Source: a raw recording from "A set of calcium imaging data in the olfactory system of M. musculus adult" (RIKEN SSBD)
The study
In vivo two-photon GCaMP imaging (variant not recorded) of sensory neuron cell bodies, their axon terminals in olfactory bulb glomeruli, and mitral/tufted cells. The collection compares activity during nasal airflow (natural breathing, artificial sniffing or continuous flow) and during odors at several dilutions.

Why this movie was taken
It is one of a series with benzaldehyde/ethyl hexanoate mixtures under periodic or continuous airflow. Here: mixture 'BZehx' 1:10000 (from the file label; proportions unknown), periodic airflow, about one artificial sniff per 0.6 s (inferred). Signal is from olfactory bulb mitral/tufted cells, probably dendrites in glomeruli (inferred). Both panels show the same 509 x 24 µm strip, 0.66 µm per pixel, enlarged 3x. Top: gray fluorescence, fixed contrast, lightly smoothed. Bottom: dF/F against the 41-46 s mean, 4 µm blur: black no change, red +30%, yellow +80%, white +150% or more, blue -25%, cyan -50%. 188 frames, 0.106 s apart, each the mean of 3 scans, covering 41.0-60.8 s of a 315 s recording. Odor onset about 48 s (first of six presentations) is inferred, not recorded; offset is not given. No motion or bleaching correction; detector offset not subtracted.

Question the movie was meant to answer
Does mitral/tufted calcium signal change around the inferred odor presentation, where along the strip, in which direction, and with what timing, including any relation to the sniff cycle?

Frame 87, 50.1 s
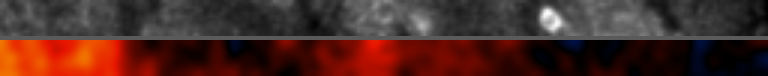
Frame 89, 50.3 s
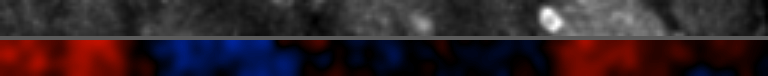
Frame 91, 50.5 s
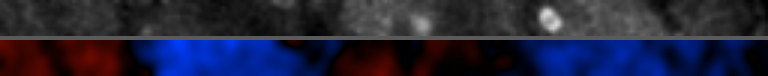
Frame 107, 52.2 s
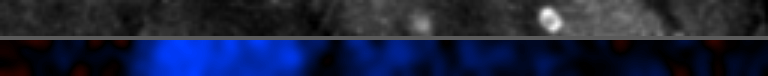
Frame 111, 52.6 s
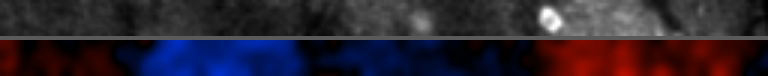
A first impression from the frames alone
A strongly odor-excited territory falls below its own baseline for about 10 s, while the even more strongly excited neighbour does not. Seen: the flank reaches about +110%, is below its mean by 50.3 s, keeps deepening to about -25% or lower at 51.7-52.3 s, and recovers slowly, still averaging about 7% low near 60.8 s. The end of the strip exceeds +150% yet settles near its mean. The depression deepens for about 2 s after excitation has faded, which is slower than the clearance seen in the tuft (some 23 points in 0.2 s). Notes on companion recordings say it repeats with a related mixture and shrinks to 3-7% under continuous airflow. Inference: the odor may temporarily remove tonic, airflow-dependent firing in this glomerulus, through adapted receptor input, presynaptic inhibition of terminals or prolonged local inhibition. The size of the odor response does not predict it. Prolonged post-odor inhibition is known in mitral/tufted cells, but its dependence on airflow would be the notable part.

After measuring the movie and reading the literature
One glomerulus follows sniffs weakly after odor
After a short odor puff, one strongly excited patch of the mouse olfactory bulb stays dim for about ten seconds and pulses only weakly with each artificial sniff; this was seen in both periodic-airflow movies, and why it happens is not known.

The cause of this effect is untested: there is one output channel, one presentation per movie, one strip, and no odor, airflow or receptor record. What follows is what the pixels support.

The olfactory bulb answers to air as well as odor, and under periodic airflow these territories pulse every 0.60 s. After the first odor puff one of them, the flank, goes dark. It rises to about +106%, then falls to -21% at 51-53 s in the display's units, or -44% in the linearised gray panel, where pre-odor windows stay within -1.2 to +1.5%. It is still 14% low at 60.5 s. Body, tuft and right territory hold, and the image shifts by at most a quarter pixel.

The flank's sniff pulses shrink as well, at unchanged phase. They fall to 27-40% of their earlier size, depending on the panel used, and to 35-54% in movie 28, while the tuft keeps 92-99%. Mean and pulse size then recover together. This fits a lowered gain for airflow-driven activity. A plain subtractive shift predicts nearly intact pulses; one seen through a steep indicator comes closer and is not excluded.

Several results limit this reading. Uniform dimming is not excluded by pulse size alone; it is unlikely because the more excited end does not dim and because similar odor peaks under continuous flow leave smaller drops. The tuft also loses more pulse than mean while it is suppressed during odor, so this is a general mark of suppression here. The centre is excited and sniff-modulated but drops only 5-7%. Continuous flow raises the flank's baseline, and that excess is not suppressed in proportion.

Two parts of the first reading change. The apparent two-second deepening is weak evidence of slow build-up, because pulse size is already lowest near 51 s. The contrast with the end may be a floor effect, since the end hardly pulses beforehand.

The drop repeats in 1 of 1 other periodic movie and, smaller, in 1 of 2 continuous movies (-17%); the second (-9%) is ambiguous because other territories sag too. Display, averaging and gamma cannot create it, but the short excerpt hides recovery and trial variability.

Post-odor suppression of excited glomeruli is known (PMC13066794), and mitral/tufted suppression has been tied to reduced glutamate (PMC8059884). What may be new is the weakened sniff-following and its dependence on airflow pattern. The probable source paper could not be opened and may show it. The decisive test is all six presentations with receptor terminals and a calcium-independent channel.

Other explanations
1) Local GABAergic or intrinsic mitral/tufted suppression without loss of receptor input, ~35%: not separable from receptor adaptation in one output channel. 2) Subtractive inhibition seen through a nonlinear indicator (or spike threshold), ~20%, overlaps with 1: predicts 45-69% amplitude for a cubic indicator, close to the colour-panel value in movie 28 (54%). 3) Lingering odor that inhibits this territory, ~10%: the end stays raised to ~53 s in the main movie and throughout movie 25 (+34 to +9 to +14%). 4) Lateral inhibition from other glomeruli, ~10%. 5) Uniform optical dimming (blood volume, pH), ~8%: the amplitude test does NOT clearly exclude it. It predicts 42-56% amplitude for assumed zero 0-0.03 and 31% for 0.045, and the observed 27-54% spans this. Against it are the size, its absence in the more excited end, and the smaller drop under continuous flow for a similar odor peak. 6) Axial motion, ~3%: steady body, tuft and right territory, sharp borders, repeat. 7) Bleaching, <1%: recovers.

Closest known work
Nearest, PMC13066794 (opened): mitral/tufted glomerular dendrites, awake Thy1-GCaMP6f mice, 5 s odors; OFF responses anticorrelated with ON responses, with suppression of ON-responding glomeruli lasting seconds or more. Same: an excited glomerulus falls below baseline for seconds in the same compartment. Left as new: reduced sniff-locked amplitude at unchanged phase during that suppression, and a smaller drop under continuous airflow; neither was found in the passages I read. PMC8059884 (opened): suppressive mitral/tufted calcium signals usually accompany reduced glutamate; supports an input cause, but during odor. PMC6597857 (opened): artificial inhalation, clean-air responses, inhalation-linked suppression; passages read do not describe long post-odor loss. PMC7378796 (opened): sniff-locking in receptor and mitral/tufted signals. PMC11908152 (opened): concentration-dependent suppression. PMC5719977 (opened; little relevant text returned). PMC4585128 (opening only): habituation after 30 s odor and reduced peripheral input. PMC4299258 unavailable. Patterson 2013 known only by citation.

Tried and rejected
Lateral motion, saturation, dark clipping, repeated frames and bleaching as causes. Three-scan averaging and smoothing: same before and after odor, 5.7 frames per sniff, and tuft and right amplitudes survive it, so averaging cannot create a territory-limited change; gamma choice changes the remaining amplitude only from 27 to 33% (main) and 35 to 43% (movie 28), the colour panel gives 40 and 54%. The excerpt (19.8 s, 7 s of baseline) cannot show full recovery, slow drift or trial variability. Withdrawn: my earlier claim that amplitude versus mean rules out uniform dimming. Odor-response size as predictor: column correlation -0.11 and -0.08. Sniff-frequency analysis in continuous movies: no 0.6 s rhythm, uncorrelated with mean. Recovery constants 3.3 +/- 1.7 and 2.1 +/- 0.8 s with unrecovered offsets; fit failed in movie 25; none claimed.

